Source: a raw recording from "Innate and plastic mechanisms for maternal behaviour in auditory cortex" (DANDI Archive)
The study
Mouse pups away from the nest emit ultrasonic distress calls, and virgin females can learn to retrieve them while co-housed with a mother and litter. The authors imaged calcium in excitatory or inhibitory neurons of female auditory cortex during pure tones, recorded pup calls, and calls morphed faster or slower, asking how much call sensitivity is innate and how experience and oxytocin shape it.

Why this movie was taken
It is one of many recordings made at baseline and during co-housing, with retrieval tested every 12 hours. Mouse NV25 (C57BL/6), a co-housed virgin, was imaged in vivo when she had just begun to retrieve. Prototypical calls, those with the most common interval between syllables, were played (session label: 71B, J4A, 61F); sound times are not stored. One grey two-photon panel shows inhibitory neurons with a calcium indicator (type not recorded); a cell brightens as calcium rises with firing. The clip is 59.14 s, 232 frames at about 3.9 per second, from raw frames 392-625 of 1220. Three-frame running mean (0.8 s), light smoothing, fixed contrast; no motion or bleaching correction, so the whole field may shift. Scale unknown; the picture may be rotated or mirrored. The clip was not chosen for its content and may be uneventful.

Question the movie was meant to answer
Do inhibitory neurons in this field change brightness during the recording, and if so which cells, when, and together or separately?

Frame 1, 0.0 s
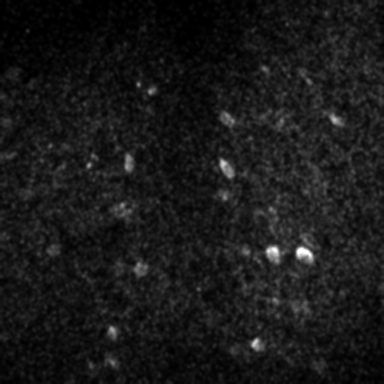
Inhibitory (GABA-releasing) neurons in the auditory cortex of a virgin female who has just begun retrieving pups are being imaged through a calcium indicator while pup calls are played. In cortex generally, these sparse interneurons receive thalamic and local excitatory input and release GABA onto pyramidal cells and each other, shaping the timing and selectivity of sound responses. When one fires, calcium enters through voltage-gated channels, binds the indicator and raises its fluorescence, which then decays over a second or so as calcium is pumped out. The recording asks whether call-driven spiking reaches these cells one by one or as a group.

At this moment about a dozen or more somata stand out, scattered as expected for a minority cell class, some round and others spindle-shaped, over faint signal that is probably neuropil and out-of-focus cells. Two neighbouring somata are by far the brightest, one with a crescent-like bright edge, perhaps indicator lying around a dimmer nucleus. They may be firing now, but a single frame cannot separate high calcium from strong indicator expression or better focus. The dim somata may be quiet, weakly labelled or partly out of plane. These levels serve as the baseline for each cell, and whether a call is playing is unknown.

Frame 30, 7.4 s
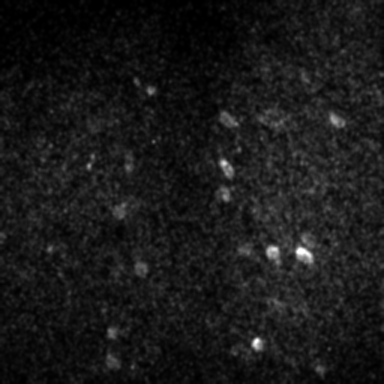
Inhibitory neurons are already changing brightness, mostly one by one. The small round soma well below the bright pair is the clearest: its indicator signal falls by half within about two seconds, nearly triples by 4.1 s, sinks again by 6.1 s and is bright once more at 7.4 s. Separate calcium rises, each from a burst of spikes and followed by clearance, would fit this. The tissue hardly shifts sideways and the elongated central cell stays within about a tenth of its brightness, so a focus change large enough to hide one soma is unlikely, though not excluded. Whether calls drove the bursts is unknown.

The small soma low on the opposite side roughly doubles at the same moment, near 4.1 s, and a weak soma farther up that side follows by about 4.6 s. Shared input could do this, but one coincidence proves little. The bright pair stays bright throughout, longer than one transient should last, so strong expression or sustained firing is likelier there. The upright oval soma on the opposite side fades by about 3.6 s and stays dim. The neuropil between cells stays flat, so no field-wide rise occurs.

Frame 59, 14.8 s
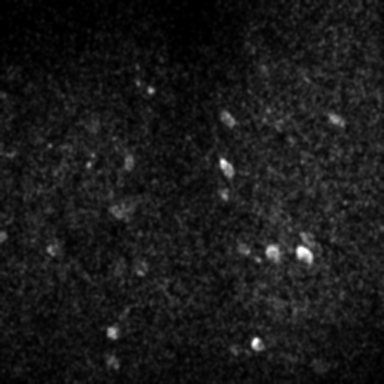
The inhibitory neurons still change individually, with no rise shared across the field. The small round soma below the bright pair keeps its signal well above its earlier troughs through all seven seconds, wavering by about a fifth. Sustained or closely repeated firing could keep its calcium up. Because the same cell was some threefold dimmer moments before, in tissue that has not visibly moved, strong labelling alone does not explain the plateau.

The clearest new candidate is the small soma on the opposite side of the lower field. It is dim until about 10 s, brighter by 11.3 s, dips, then is brighter again at 13.6 and 14.8 s, as renewed spiking might produce. The faint neighbour beside the bright pair also strengthens around 11–12 s, but its outline changes too, so a slight shift in plane is plausible.

Meanwhile, the soma below the elongated central cell fades. The bright pair only fluctuates slightly, with no clear transient. Without sound times, none of this can be assigned to calls.

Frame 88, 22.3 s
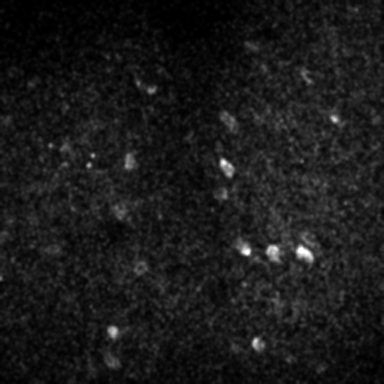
Two inhibitory neurons rise in turn rather than together. The small round soma below the bright pair drops to about half its plateau by 16.9 s, then more than doubles within roughly a second to a peak near 18 s, keeping the same compact outline. Voltage-gated calcium entry during a burst would give so fast an onset, and its slower fall to 22.3 s fits clearance interrupted by further spikes.

The faint neuron lined up beside the pair then begins to climb at about 20.2 s, more than doubles over two seconds and rivals its neighbours by 22.3 s. The pair keeps its shape and brightness, so a field-wide focus shift is unlikely, though local tissue movement is not excluded. The pair does not join in, and the neuropil stays flat, so close neighbours are not firing as a unit here.

The small soma across the lower field stays fairly bright, making its earlier rise look less like a single brief transient. The cell above the elongated central one dims with a blurring outline, so calcium decline and loss of focus both remain possible.

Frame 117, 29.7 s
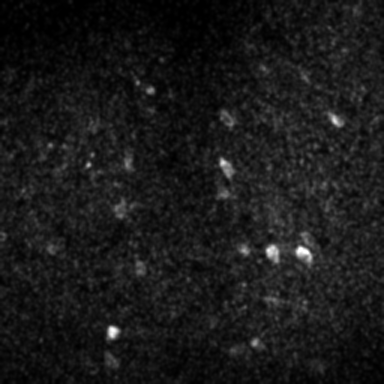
The inhibitory neurons are still not acting together: two small somata low in the field now move in opposite directions. The one on the far side sinks by 26–27 s, then more than doubles to its brightest so far at 28.4–29.7 s while keeping a compact outline, as renewed spiking would produce. The one below the bright pair peaks near 24.8 s and is at about half that by 29.7 s, consistent with calcium being cleared as its firing slows.

The faint neighbour beside the pair dims by about a third at 24.5 s, is at its brightest near 25.6 s and fades gradually to 29.7 s. Two closely spaced bursts could give this course. Fine processes below the pair come and go, so small depth changes may contribute, but the pair and the elongated central cell keep their brightness and outline, which makes movement a weaker explanation than firing. The spindle-shaped soma across from the upper central cell brightens by about a third between 25.3 and 26.1 s and stays bright, a plausible calcium rise. The neuropil remains flat.

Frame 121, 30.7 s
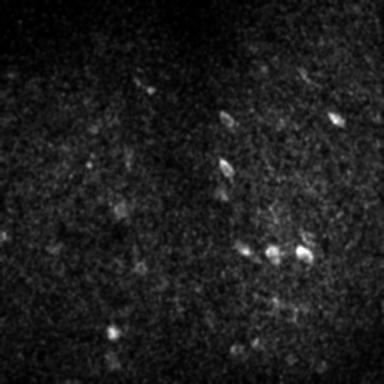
The neuropil, the mesh of labelled dendrites and axons between the somata, brightens for the first time across the whole field. From 30.0 s its signal climbs steadily and by 30.7 s is about 12–18% above its quiet level on both sides, after half a minute within a few per cent of it. Shared synaptic drive to many interneurons, spiking in their axons, or both would raise calcium this way. A depth shift should trade structures in and out rather than lift every part of the field.

The faint neuron beside the bright pair brightens steadily with it, stretching from a round spot into a spindle with a faint tail. A rise in calcium could lift its dim processes above background, though a small change of plane could also add them. Fine processes, probably dendrites or axons, appear above and below the pair, whose own outlines barely change.

Not every cell joins. The far-side soma low in the field dims by more than a third after its 28–29.7 s peak, as calcium clearance would produce, and the spindle-shaped soma stays bright without a clear new transient. What drives the shared rise is not recorded.

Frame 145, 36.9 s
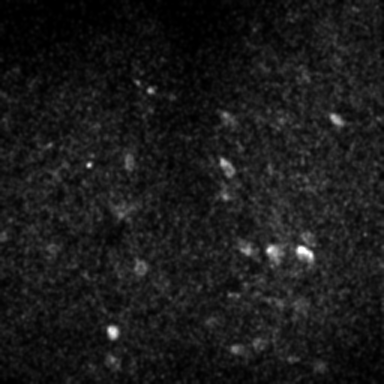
The shared neuropil rise crests at about 31.2 s, nearly a fifth above its quiet level throughout the field, and is gone by 32.5 s. Several inhibitory neurons peak with or just after it, near 31.7 s: the immediate neighbour of the small round soma more than doubles, the far-side soma low in the field climbs by well over half, and the spindle-shaped soma brightens. A smaller neuropil rise near 35.8 s again brings up the neighbour, the far-side soma and the faint neuron beside the pair together. Common excitatory input would explain this better than unrelated bursts.

The small round soma does the reverse: a dim ring at 31.7 s, a compact bright body at 33.6–33.8 s, and dim and ring-like again by 35.8 s. A quiet cell with an indicator-poor nucleus would look like a ring, so firing between the shared rises is possible, but its outline changes enough that a small shift of plane may add to it. The far-side soma keeps its compact shape throughout, and the pair and elongated cell keep theirs until at least 33.8 s, so movement alone does not explain the interval. Sound, arousal and body movement could all be the common drive.

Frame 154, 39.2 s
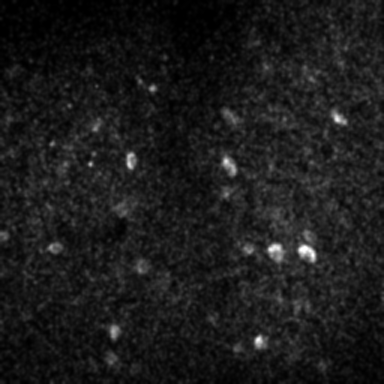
The cortex itself begins to shift sideways at about 37.5 s, by roughly a tenth of a soma's width, the first sustained displacement in the clip. The mouse has probably changed posture or become active, so brightness changes here need more caution than before.

The inhibitory neurons do not respond as one. The far-side soma low in the field falls to about half its 36.9 s level over two seconds, as calcium extrusion after spiking would produce. The small round soma below the bright pair goes from a dim ring to a compact bright body by about 38.5 s while its immediate neighbour fades, the same exchange as around 33.8 s. Firing or a small change of plane could cause it.

The upright oval soma across from the elongated central cell is faint until about 37.9 s, then roughly doubles within a second while remaining an oval ring, as calcium entering its cytoplasm would produce. A weak soma lower on that side sharpens into a ring too, so better focus could explain both. The neuropil stays near its quiet level, so no shared surge accompanies these changes.

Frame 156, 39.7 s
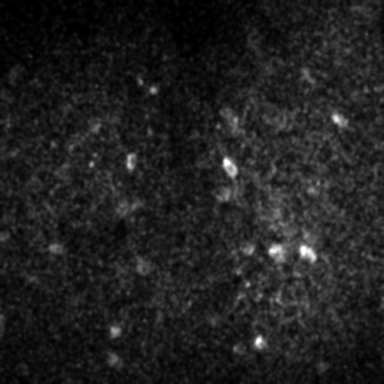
The labelled neuropil brightens abruptly across the whole field, the strongest shared event so far. Within about half a second its signal climbs by roughly 10% on the side away from the bright pair and by about a third on their side, and it is still rising at 39.7 s. Many interneuron dendrites and axons have probably taken in calcium at once, through shared synaptic drive, spiking in axons, or both. A depth shift should exchange structures rather than lift every part of the field, and a change in excitation light would also brighten the pair, which does not follow.

The elongated central cell joins in, gaining about half in signal over its surroundings as it sharpens into a ring, so real firing is likely there. Most other somata do not: the pair's outlines become more notched, the pale soma touching one of them blurs, and the upright oval cell dims and loses part of its rim.

These altered outlines, and the slow sideways shift of the cortex since about 37.5 s, show that the tissue is also moving. In mouse auditory cortex, VIP interneurons, one inhibitory class, are activated when the animal moves [PMC6751373]; a movement- or arousal-linked drive is therefore possible, as is a call.

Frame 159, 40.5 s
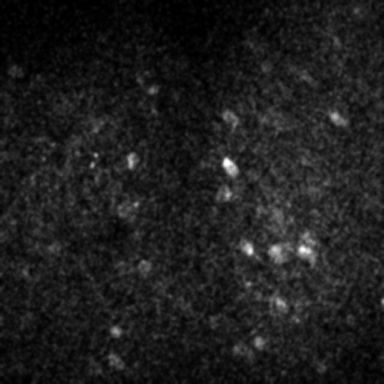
The field-wide neuropil surge peaks at about 40 s, some 30–50% above its quiet level in every quarter of the field, then loses more than half of that by 40.5 s, as calcium is cleared from many fine dendrites and axons. A rise and fall this brief fits one synchronous volley of activity in the network.

The somata take part unequally. The elongated cell reaches its brightest so far, its dark centre partly filling in. The faint neuron beside the bright pair brightens progressively, gaining more than half, and extends a thin tail toward its neighbour; a burst would raise both soma and process. The mesh below the pair gives way to a compact, soma-like body that was not distinct before, which could be a cell made visible by firing or one brought into focus.

Movement is real here too. Both members of the pair dim by about a fifth to a third and change outline, and the pale soma touching one of them becomes more distinct. These cells cannot be read as less active, because the plane through them has probably changed. The small round soma below and the spindle-shaped soma also dim.

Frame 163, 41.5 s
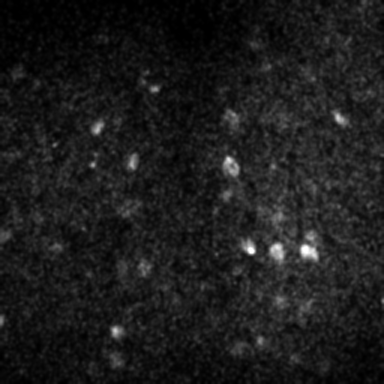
The inhibitory neurons remain more active than before the surge, with single cells now standing out over neuropil that is still about 5–20% above its quiet level. The faint neuron beside the bright pair climbs further until about 41 s, then shrinks to a bright spot as its tail disappears. A small soma in the upper field on the far side, barely visible at 40.5 s, more than doubles its contrast with the neuropil by 41.5 s, as a burst of spikes could produce. It also gains a clear outline, so focus may contribute.

Movement still complicates the row. The compact soma that had appeared below the bright pair stays distinct until about 41.2 s, then loses half its signal by 41.5 s, faster than most calcium tails, so loss of focus is likely part of it. The elongated cell opens from a filled body into a ring, probably a section through its indicator-poor nucleus, and both members of the pair recover as their outlines become more compact. The cortex is now displaced by about a fifth of a soma's width, so individual firing and new cross-sections are both in play.

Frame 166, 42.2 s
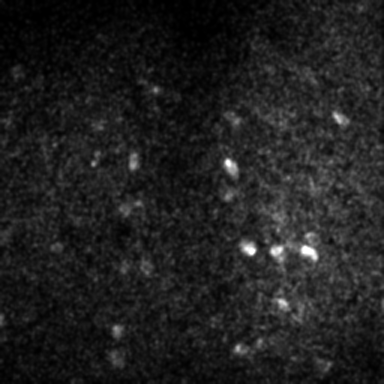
A second shared surge begins in the neuropil, stronger on the side of the bright row this time. Between 41.5 and 42.2 s the signal there climbs to about 35–50% above its quiet level, while the far side rises only to 10–15%. Interneuron dendrites and axons near the row are probably receiving another volley of input or firing together.

The compact soma below the bright pair, nearly lost at 41.5 s, reappears as the surge builds, and the faint neuron beside the pair broadens from a bright spot into a fuller body. Both brightened around the first surge as well, which suggests they are recruited with the neuropil, although changing outlines leave room for movement. The elongated cell's ring closes into a body brightest at one end.

The small soma in the upper far field fades steadily over the same time and is almost gone by 42.2 s, a rise and fall that a short burst with calcium clearance could give. Low in the field, the small round soma dims while its immediate neighbour brightens. The activity is therefore shared by some cells and not others, and no sound time links it to a call.

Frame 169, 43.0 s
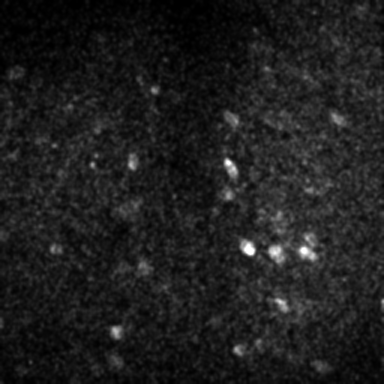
The second neuropil surge crests at about 42.2–42.5 s and then subsides by 43.0 s, carrying two inhibitory neurons to their strongest signals so far. The faint neuron beside the bright pair reaches nearly three times its level of a few seconds earlier, and the compact soma below the pair peaks at 42.5 s, about five times as bright against its surroundings as before the first surge, and then declines. Calcium building up over successive bursts would explain why these cells now exceed their response to the first surge.

The bright pair does not follow. The outer cell touching the pale soma loses its solid crescent and becomes two unequal lobes, while the middle cell spreads from a compact cap into a fuller body. Such reshaping points to new cross-sections, so their brightness says little about firing here.

The small far-side soma low in the field begins to brighten and becomes more compact by 43.0 s. Toward the upper field, the upper central cell regains an oval outline while the spindle-shaped soma across from it fades, which calcium clearance or movement could cause.

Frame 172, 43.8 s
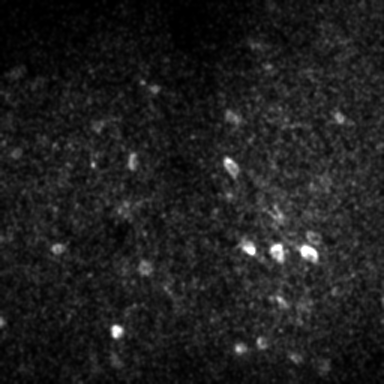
Many interneurons now gain signal within the same 0.8 s, a shared rise among somata that follows the second neuropil surge. The small far-side soma low in the field brightens by more than half while staying compact, a weak soma farther up that side also climbs by about half, and the immediate neighbour of the small round soma brightens as it sharpens into a ring. The faint neuron beside the bright pair stays close to its peak. Cells far apart rising together suggests common input, with spikes adding calcium to somata as the neuropil signal levels off.

In the row of three, both members of the pair strengthen as well. The outer cell fuses its two lobes back into a solid crescent and the middle cell brightens into a cap over a dimmer centre, probably cytoplasm around an indicator-poor nucleus. Because their outlines are being restored, part of that gain comes from returning focus.

The elongated cell opens into a ring and the soma below it fades, so recruitment is partial. The cortex stays displaced but moves little sideways over this interval, which makes movement a poor explanation for the rise in every one of these cells.

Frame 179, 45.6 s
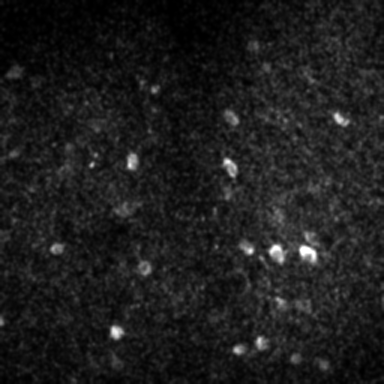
The shared somatic rise reaches its height at about 44–44.5 s and then begins to decay. The far-side soma low in the field peaks at 44 s, followed within half a second by the weak soma farther up that side, now about three times its level before the rise, while the round soma's neighbour stays near its maximum. Peaks this close in cells spread across the field fit common drive better than a change of plane, and the far-side soma keeps its shape throughout.

The faint neuron beside the bright pair then falls by about half between 44.5 and 45.6 s, keeping one bright end, a course that suits calcium extrusion after sustained firing. The neuropil drifts down slowly over the same period, still some 20% above its quiet level near the row.

Other cells join late. The upright oval soma across from the elongated cell and the spindle-shaped soma across from the upper central cell both gain signal only in the last second, as the earlier cells decline. Staggered firing is plausible, but the spindle-shaped cell also widens into a curved body, so a new cross-section may contribute. The pair stays bright with only a modest fall.

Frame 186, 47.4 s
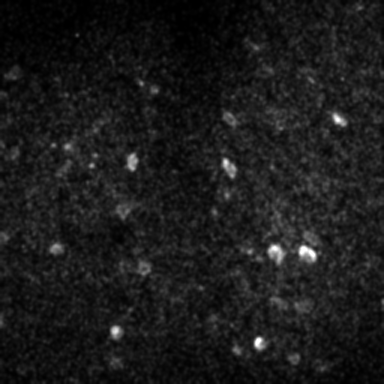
The episode of raised activity that began near 39 s is ending. The neuropil eases back to near its quiet level by 47.4 s, and the faint inhibitory neuron beside the bright pair completes its decline, reaching only a small spot by about 46.6 s. Its fall of roughly two seconds, after several seconds of strong signal, is what calcium extrusion would give once a long bout of firing stops, and the neighbouring pair stays bright throughout.

The remaining somata do not fall in step. The far-side soma low in the field and the immediate neighbour of the small round soma both decline, the neighbour by nearly half. The round soma itself brightens by more than half to about 46.6 s and stays compact and bright, so it is active, or better focused, just as the others quieten, as it was between the earlier shared rises. The spindle-shaped soma across from the upper central cell peaks at about 46.1–46.6 s as it contracts to a compact body. Small bright spots, probably cut processes, appear beyond the upright oval cell.

Firing out of phase with the shared episode could explain the round cell, but a small change of plane is not excluded for it.

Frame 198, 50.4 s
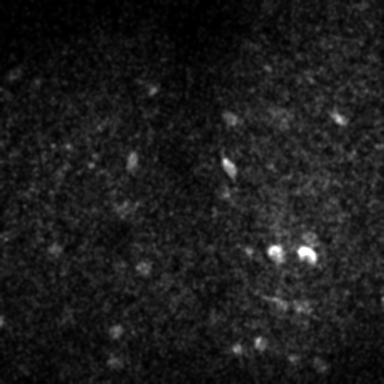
Several inhibitory neurons lose signal over the last second or two, and falling activity or a small change of plane could each explain it. The small round soma below the bright pair stays compact and bright until about 48.6 s, then drops to half by 50.4 s as its immediate neighbour brightens. The far-side soma low in the field recovers slightly to about 49.9 s, then falls sharply to about half by 50.4 s while keeping its compact form. Both would decay like this as calcium is extruded after firing; the round cell had been bright since about 46 s.

Other changes fit movement better. The elongated cell fills into a smooth spindle with a thin tail, and below the pair a spot at 49.9 s lengthens into a strand by 50.4 s, probably a dendrite or axon entering the plane. The pair brightens by about a sixth as its outer cell sharpens into a crescent, without a clear transient.

The neuropil near the row lifts by only about a tenth around 50 s, far less than in the surges after 39 s, so no strong shared drive returns here. The upright oval soma fades on its own slower course.

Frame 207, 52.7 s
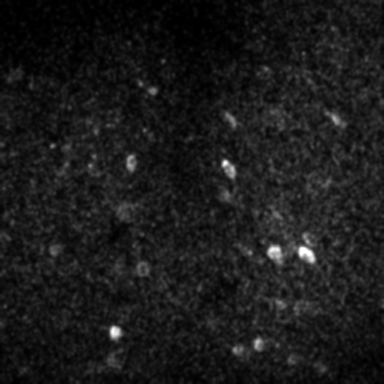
The small far-side inhibitory neuron low in the field fires again, most probably. Its soma is dim at 50.4 s, gains signal over the next second and climbs through 52.0 s to more than double by 52.7 s while staying compact and in place. A rise spread over about 1.5–2 s suits repeated spikes adding calcium faster than it is cleared, and the cell rose in the same way near 29, 32, 36 and 44 s.

This time it acts nearly alone: the small round soma below the bright pair and that cell's immediate neighbour change little, although the neighbour shared several of the earlier rises. The neuropil shows only small ripples, so no strong common drive is evident.

Some outlines still change. The strand below the pair fades by about 52 s, the outer cell's crescent fills in and the upper central cell narrows, so a slight change of plane could contribute. The pair shows no matching rise, and the link of this firing to calls is unknown.

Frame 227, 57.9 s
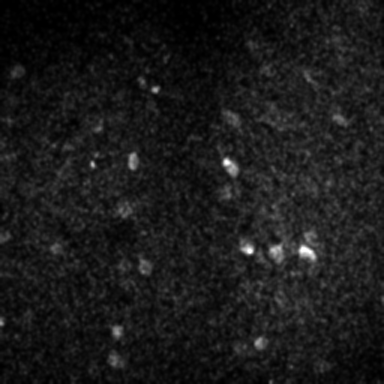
The small far-side inhibitory neuron low in the field rises in two steps and then decays, the course expected of repeated firing followed by calcium clearance. After a dip at 53.5 s its soma climbs about a quarter above its 52.7–53 s level, to its maximum at about 54.3–55.6 s, then loses over half its signal between 55.6 and 57.1 s and is dim by 57.9 s, keeping a compact outline. A faint soma beneath it becomes a little clearer as it dims, but its unchanged shape makes loss of focus the weaker explanation.

The upright oval soma across from the elongated cell follows with its strongest rise, nearly doubling from about 54 s to a peak near 56.3 s before falling again, and the small round soma peaks close to it, near 56.6 s. These staggered peaks suggest separate bouts of firing, not one common event, and the neuropil stays close to its quiet level.

The faint neuron beside the bright pair then brightens sharply between 57.1 and 57.9 s, as a burst of spikes could produce. Its brightness is concentrated at one end and the middle cell changes outline, so a new cross-section may add to it.

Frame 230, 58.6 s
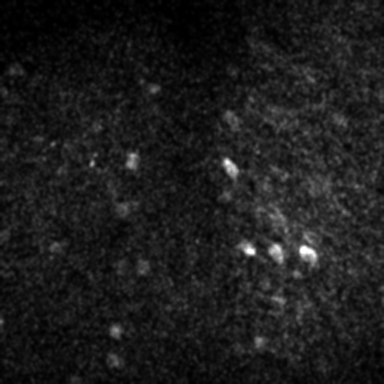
A new shared rise is building in the neuropil around the bright row. Between 57.9 and 58.6 s the labelled processes there gain about 10–20%, and strands, probably dendrites or axons, emerge progressively above the row of three, while the far side of the field stays at its quiet level. As in the surges after 39 s, shared synaptic drive or spiking in these processes would raise calcium together, now over a smaller territory.

The faint neuron beside the pair, which also took part in those surges, is bright and tapers into a faint tail, and the elongated cell gains a little as it smooths into a spindle. A burst in both would fit, since each brightened with the neuropil before.

Some movement accompanies it: a strand appears below the bright pair, the middle cell becomes a teardrop and the outer cell's crescent fills in and extends. New cross-sections can therefore account for those outlines, though not easily for the broad neuropil rise. The small round soma keeps dimming and several far-side somata fade, so the response is local and its trigger is unknown.

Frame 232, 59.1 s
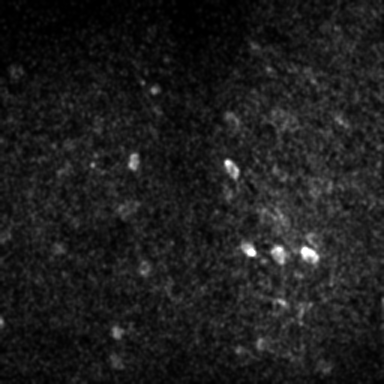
The neuropil rise around the bright row keeps growing to the last frame, by 59.1 s about 15–35% above its quiet level on that side and under 10% on the other. The three inhibitory neurons of the row strengthen with it: the faint neuron fills into a fuller body and the middle cell turns from a teardrop into a bright cap. Shared local drive, with spiking in at least the faint neuron, is a likely reading, while the changing outlines mean that part of the pair's gain may come from a new cross-section. The elongated cell opens into a ring and stays brighter than usual.

The small round soma below stays dim and the far-side soma low in the field does not respond, so the recruitment is again partial.

The clip therefore ends during the last of several shared rises, after those near 31, 40 and 42.5 s and the somatic rise at 44 s. The far-side soma low in the field, with repeated rises at constant shape, remains the best single example of firing. Sound times are missing, so none of these events can be tied to pup calls, and body movement or arousal is an equally open cause.

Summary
Inhibitory neurons release GABA onto pyramidal cells and each other. When they spike, calcium enters, the indicator brightens, and extrusion then dims it. For the first 30 s single interneurons changed brightness over a flat neuropil: the small round soma (4.1, 18 s), the faint neuron beside the bright pair (20–22 and 25.6 s) and the far-side soma low in the field (28.7 s).

Shared activity then appeared. The neuropil, the labelled dendrites and axons between cells, rose by nearly a fifth everywhere at 31.2 s, and by 30–50% in every part of the field at 40 s, falling within about a second. It rose again at 42.5 s and at 58–59 s, mainly around the bright row. The elongated cell brightened at 40 s, the faint neuron and a compact soma below the pair peaked at 42.5 s, and far-side, round-neighbour and other somata rose together at 43–44.5 s before most decayed by 47 s.

The cortex also shifted sideways from 37.5 s, by up to about a fifth of a soma's width, and several outlines changed between 39 and 48 s. Movement therefore mixes with activity there. Before 34 s reference outlines barely changed, and somata generally change little with axial shifts of a few microns [PMC7318612], so movement is a poor account of most earlier changes.

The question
Yes: inhibitory neurons change brightness, both separately and together. Separately, the round soma varied threefold in the first 28 s, and the far-side soma rose at 28.7, 31.7, 35.8, 44 and 54.5 s with a constant compact shape. The upright oval soma had its own peak near 56.3 s. Together, the neuropil and a subset of cells rose at 30–32, 39.5–40.5 and 42–45 s, and around the row at 58–59 s. Recruitment was partial: the round soma was often dim when the neuropil and faint neuron were bright, and the bright pair followed only around 44 s and at the end, when its outlines also changed. Sound times are missing, so no event can be assigned to calls.

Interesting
The neuropil surge at 40 s began about two seconds after the cortex started to shift. Movement- or arousal-linked input is a reasonable guess: in auditory cortex, VIP interneurons are activated during movement [PMC6751373], whereas arousal changes somatostatin cells more subtly and variably [PMC10216262]. A call could equally have triggered it. Confidence in a shared event is high, in its cause low. Similar field-wide rises occur in this mouse before co-housing and in another co-housed mouse, so they are not special to this stage. Sound, running and pupil records would decide.

The faint neuron and the round soma tend to oppose each other after 28 s, but not before. Inhibition between interneurons, different timing of recruitment, or different depths could each do this; confidence in any one is low. Fast volumetric imaging with a calcium-insensitive second fluorophore would separate them.

The bright pair, with crescent outlines suggesting indicator-poor nuclei, varies little. The cells could fire tonically, buffer calcium strongly, or express much indicator. Strong expression seems likeliest, with low confidence. Staining for parvalbumin, somatostatin and VIP, and recording spikes, would distinguish these.

